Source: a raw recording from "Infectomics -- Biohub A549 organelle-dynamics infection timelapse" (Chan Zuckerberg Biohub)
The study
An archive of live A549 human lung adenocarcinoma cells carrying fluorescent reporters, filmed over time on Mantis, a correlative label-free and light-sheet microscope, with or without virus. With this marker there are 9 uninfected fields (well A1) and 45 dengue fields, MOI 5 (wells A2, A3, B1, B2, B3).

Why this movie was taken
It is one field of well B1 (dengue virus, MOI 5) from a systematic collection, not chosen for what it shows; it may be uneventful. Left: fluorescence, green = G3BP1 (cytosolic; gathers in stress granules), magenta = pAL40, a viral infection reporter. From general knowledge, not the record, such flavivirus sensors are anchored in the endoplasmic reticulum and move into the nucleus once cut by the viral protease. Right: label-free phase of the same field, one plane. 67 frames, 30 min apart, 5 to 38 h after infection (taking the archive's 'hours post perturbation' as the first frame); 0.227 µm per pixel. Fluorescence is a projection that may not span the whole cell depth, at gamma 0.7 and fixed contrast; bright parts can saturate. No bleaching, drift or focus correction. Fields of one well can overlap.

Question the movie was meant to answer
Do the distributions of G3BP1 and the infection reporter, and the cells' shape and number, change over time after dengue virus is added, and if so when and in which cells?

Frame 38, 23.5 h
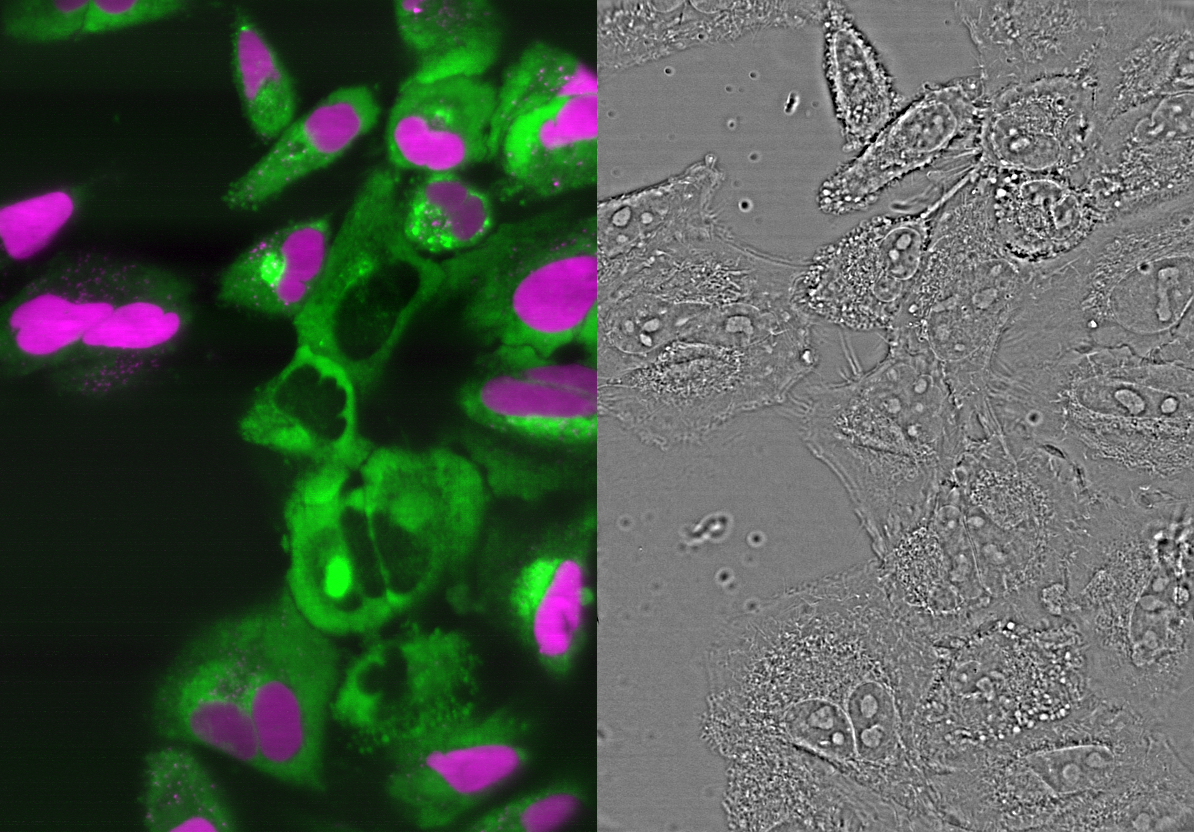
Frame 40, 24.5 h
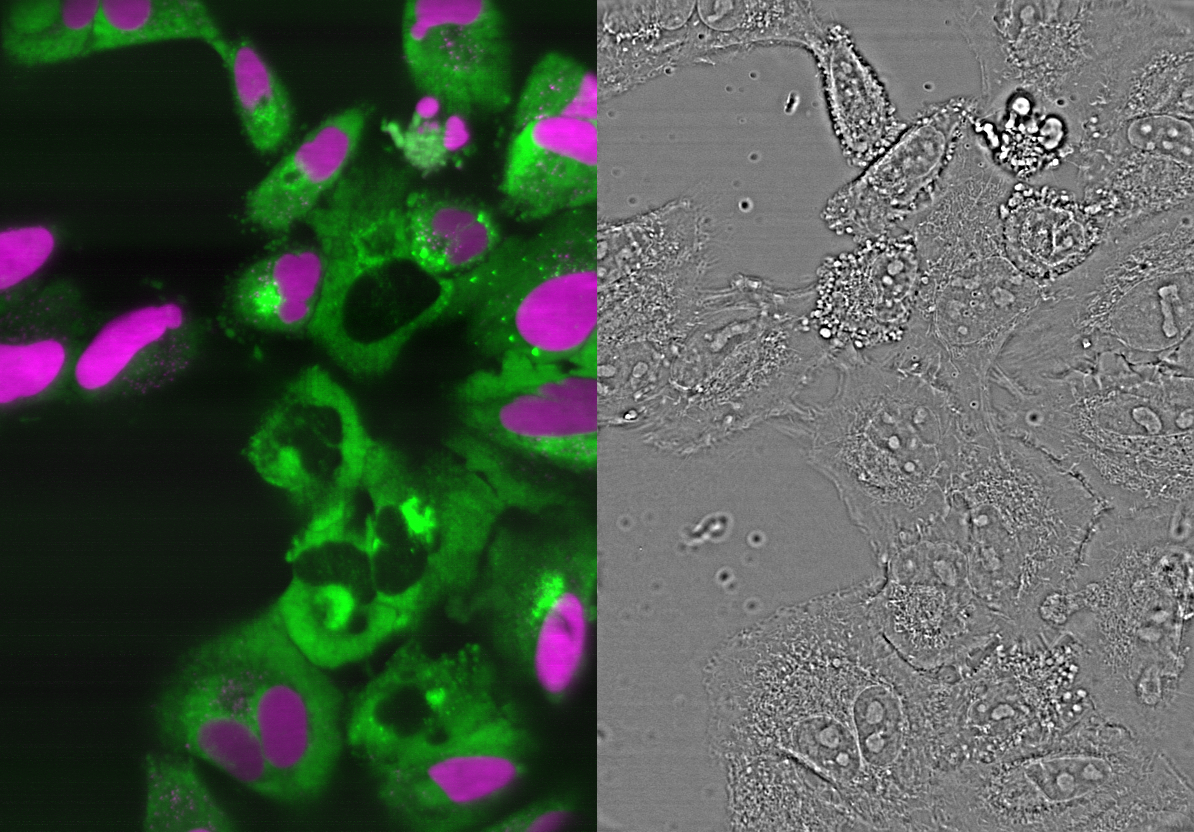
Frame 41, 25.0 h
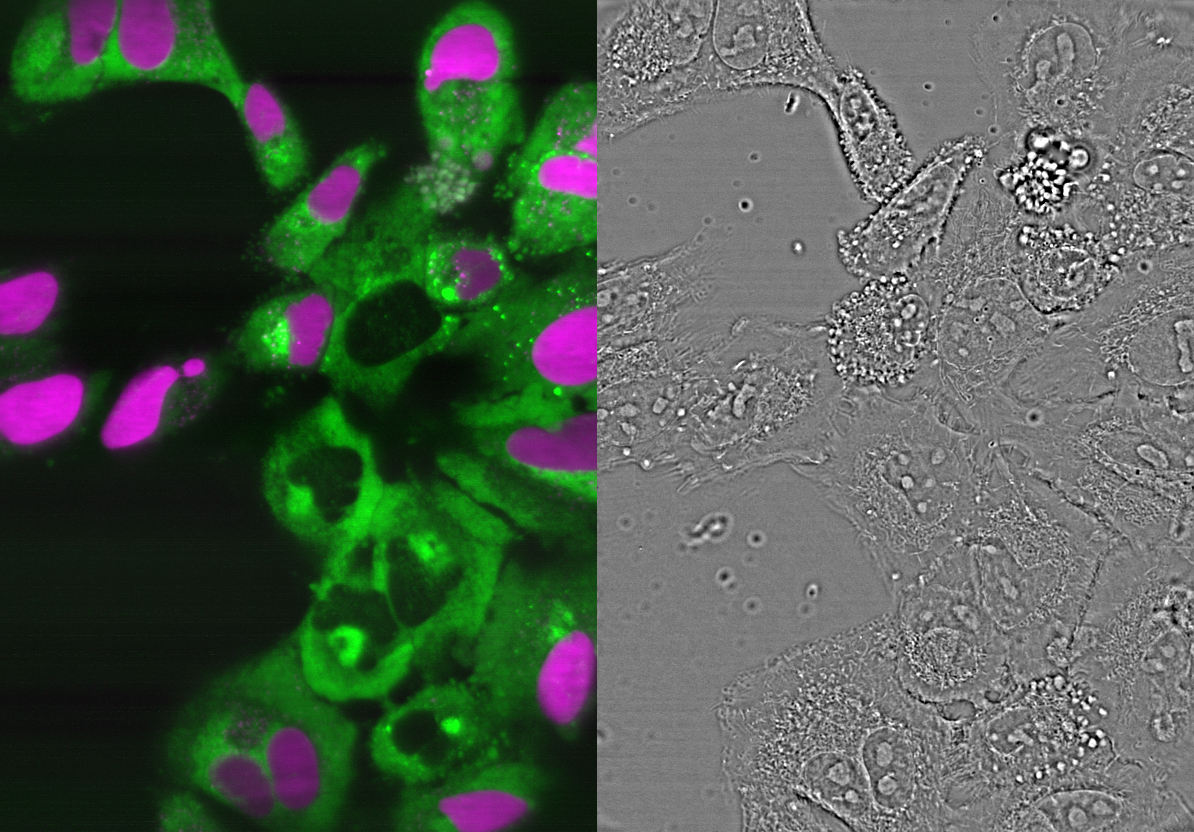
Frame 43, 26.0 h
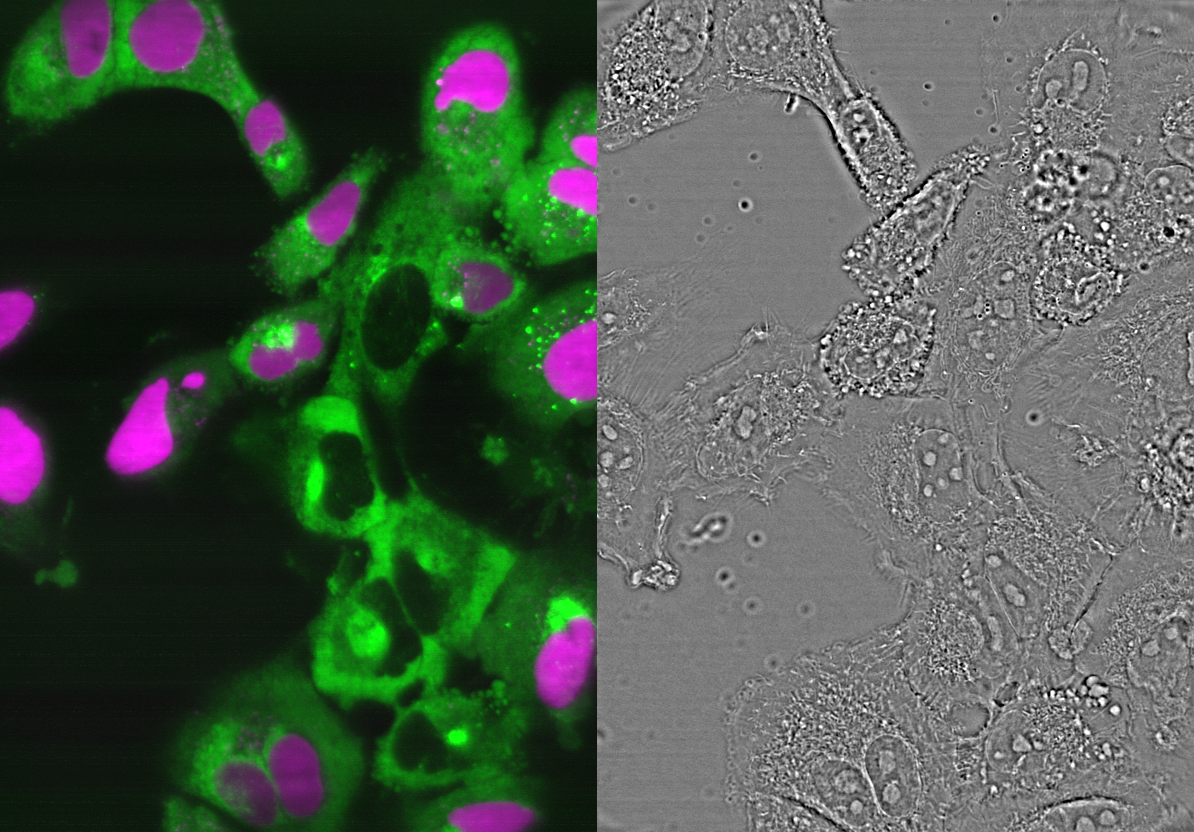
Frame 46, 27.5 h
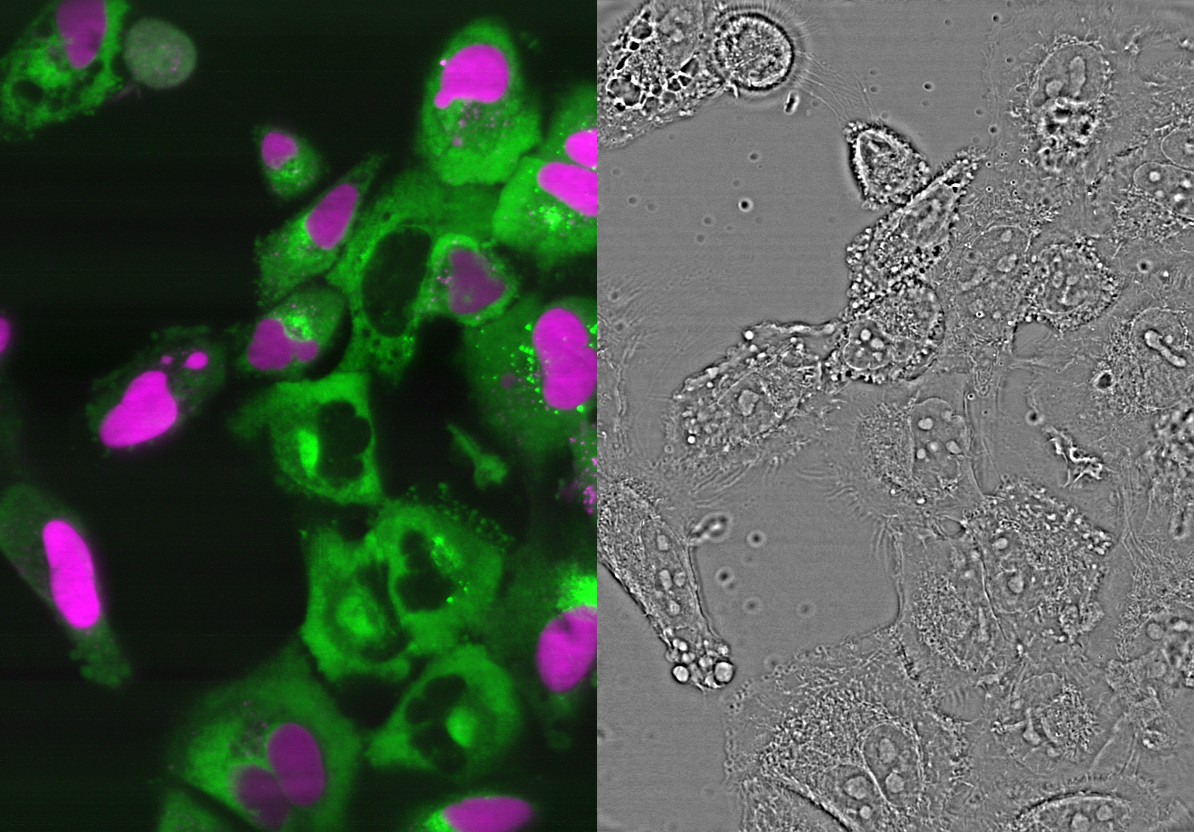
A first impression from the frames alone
A nuclear bud forms, beads along a tether, then seems to be drawn back toward the nucleus. Seen: a terminal knob at 24.5 h becomes a round body on a thin neck at 25 h. A bridge is visible at 26.5 h and a second smaller bead at 27-29 h. From 30 to 33 h the bodies come closer and shrink to a nub on an increasingly round, larger-looking nucleus; a nub remains until the cell dies at 37 h. The notes describe budding but not this apparent retraction. Inference: a tethered nuclear herniation that is partly reabsorbed as tension falls would differ from a true micronucleus. Rotation of the bud behind the nucleus could mimic it.

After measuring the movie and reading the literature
A nuclear bud stretches out, then draws back
In one dengue-infected lung cell, a small piece of the nucleus moves out on a thin thread to about 5 micrometres and comes back to rest against the nucleus within about six hours, but whether it merges again was not shown, and nuclear lobes also part and rejoin in an uninfected field.

What is missing comes first. No depth, DNA or envelope signal is available, so fusion of the bud with the nucleus and the force behind its movement cannot be tested. The complete sequence was followed in one cell (1 of 1).

In that cell the cleaved dengue reporter fills the nucleus and so outlines it. At 24.5 h a knob sits at the tip of a very elongated nucleus; at 25 h it is a rounded body of 15.6 µm² joined by a thread. The neck lengthens to 5.4 µm by 28.5 h and shortens to 0.7 µm by 29.5 h. Because a brightest-path search always finds something, I compared that path with up to four alternative routes and seven routes leading away: it exceeds all of them in 11 of 11 frames, but only narrowly at frame 46, where it also falls below the local-background 95th percentile.

Three parts of the first reading fail. The second small body lies 2.0-3.9 µm off the thread, so it is not a bead on it. The nucleus rounds without enlarging. Reabsorption is not shown: the bud docks with a visible seam at about 12 µm², mostly leaves the outline in one frame, and a body of about 5 µm² stands out again half an hour before death. Hiding in the projection explains that at least as well as merging. Projection could also foreshorten the approach, since depth is unknown; the repeated docked views make that less likely without excluding it. Display gamma, saturation and frame selection could not create the bud or thread: the thread is dim, far from saturation, and all consecutive frames were used.

One body parts and returns to contact in each of the three other dengue fields (3 of 3, selected by eye): gaps reach 2.3, 2.9 and about 5.2 µm. The last rejoining is by eye, and none shows the whole birth, thread and return sequence. One of two uninfected fields shows lobes parting and rejoining, so reversible lobing does not need infection. Rates cannot be compared, because uninfected nuclei are not filled by reporter.

No paper accompanies the record. The nearest opened paper, PMC13761373, already shows interphase reabsorption of blebs with a nuclear dye, but also finds that blebs do not rebound when force is removed, which argues against a simple elastic recoil. PMC3206950 has stalked interphase buds. What is left as new is one bud followed out on a long thread and back: a clear new case of a known kind.

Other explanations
1) Docked and hidden above or below the rounded nucleus rather than reabsorbed: about 65% for 33 h onward; abrupt loss in one frame, persistent seam, body seen again at frame 64. 2) Projection foreshortening explains the approach: about 10%; a thread seen end-on would shorten too, and depth is not available. The docked bud with a seam at several successive frames makes it less likely, but does not exclude it. 3) The late nub is the small second body: about 25%; its 4.6-5.5 µm² lies between the two. 4) A free micronucleus drifting near the nucleus: about 7%; opposed by knob and thread. 5) Dengue-specific damage: about 10%; opposed by uninfected lobing, frequencies not comparable. 6) Apoptotic fragmentation: under 5%; cell lives about 12 h more. 7) Reporter aggregate: under 5%.

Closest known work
Nearest: PMC13761373 (opened, checks, read in part): NLS-GFP time-lapse of nuclear blebs in MEF and HT1080. Same: nuclear cargo marks blebs for hours; some are reabsorbed in interphase (primary 3-4 h, secondary 1-1.5 h); secondary blebs on the same nucleus. Differs: no virus, no long-thread extension and return in the passages read, and it finds blebs plastic. PMC3206950 (opened, checks, passages): interphase buds on a thin chromatin stalk in COLO 320DM, coupled to cell blebbing; return not found in passages read. PMC9640912 (opened, a check, passages): dengue protease reporter moving from ER to nucleus; no nuclear buds found there. Abstract only: PMC7502055 (micronuclei reincorporated at mitosis), PMC7354628 (dengue protease and nucleoporins). Left as new: one bud followed out to 5.4 µm on a thread and back to contact before any mitosis, in a dengue-infected A549 cell.

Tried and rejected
Automatic search for small bright bodies mostly found puncta and dying cells; it recovered the known bud (frames 41-47), but gave no usable frequencies. Its zero in controls means nothing, because uninfected nuclei are dark; controls were viewed by their rim signal instead. Bud area after frame 56 could not be segmented, so no shrinkage rate. Total nuclear intensity could not test return of contents: it swings by more than the bud's share and is partly saturated at frames 57-59. Automatic neck tracking in B2 lost the body at frames 58-64. Rejected: bead on the thread, nuclear enlargement, demonstrated reabsorption, dengue as the cause.

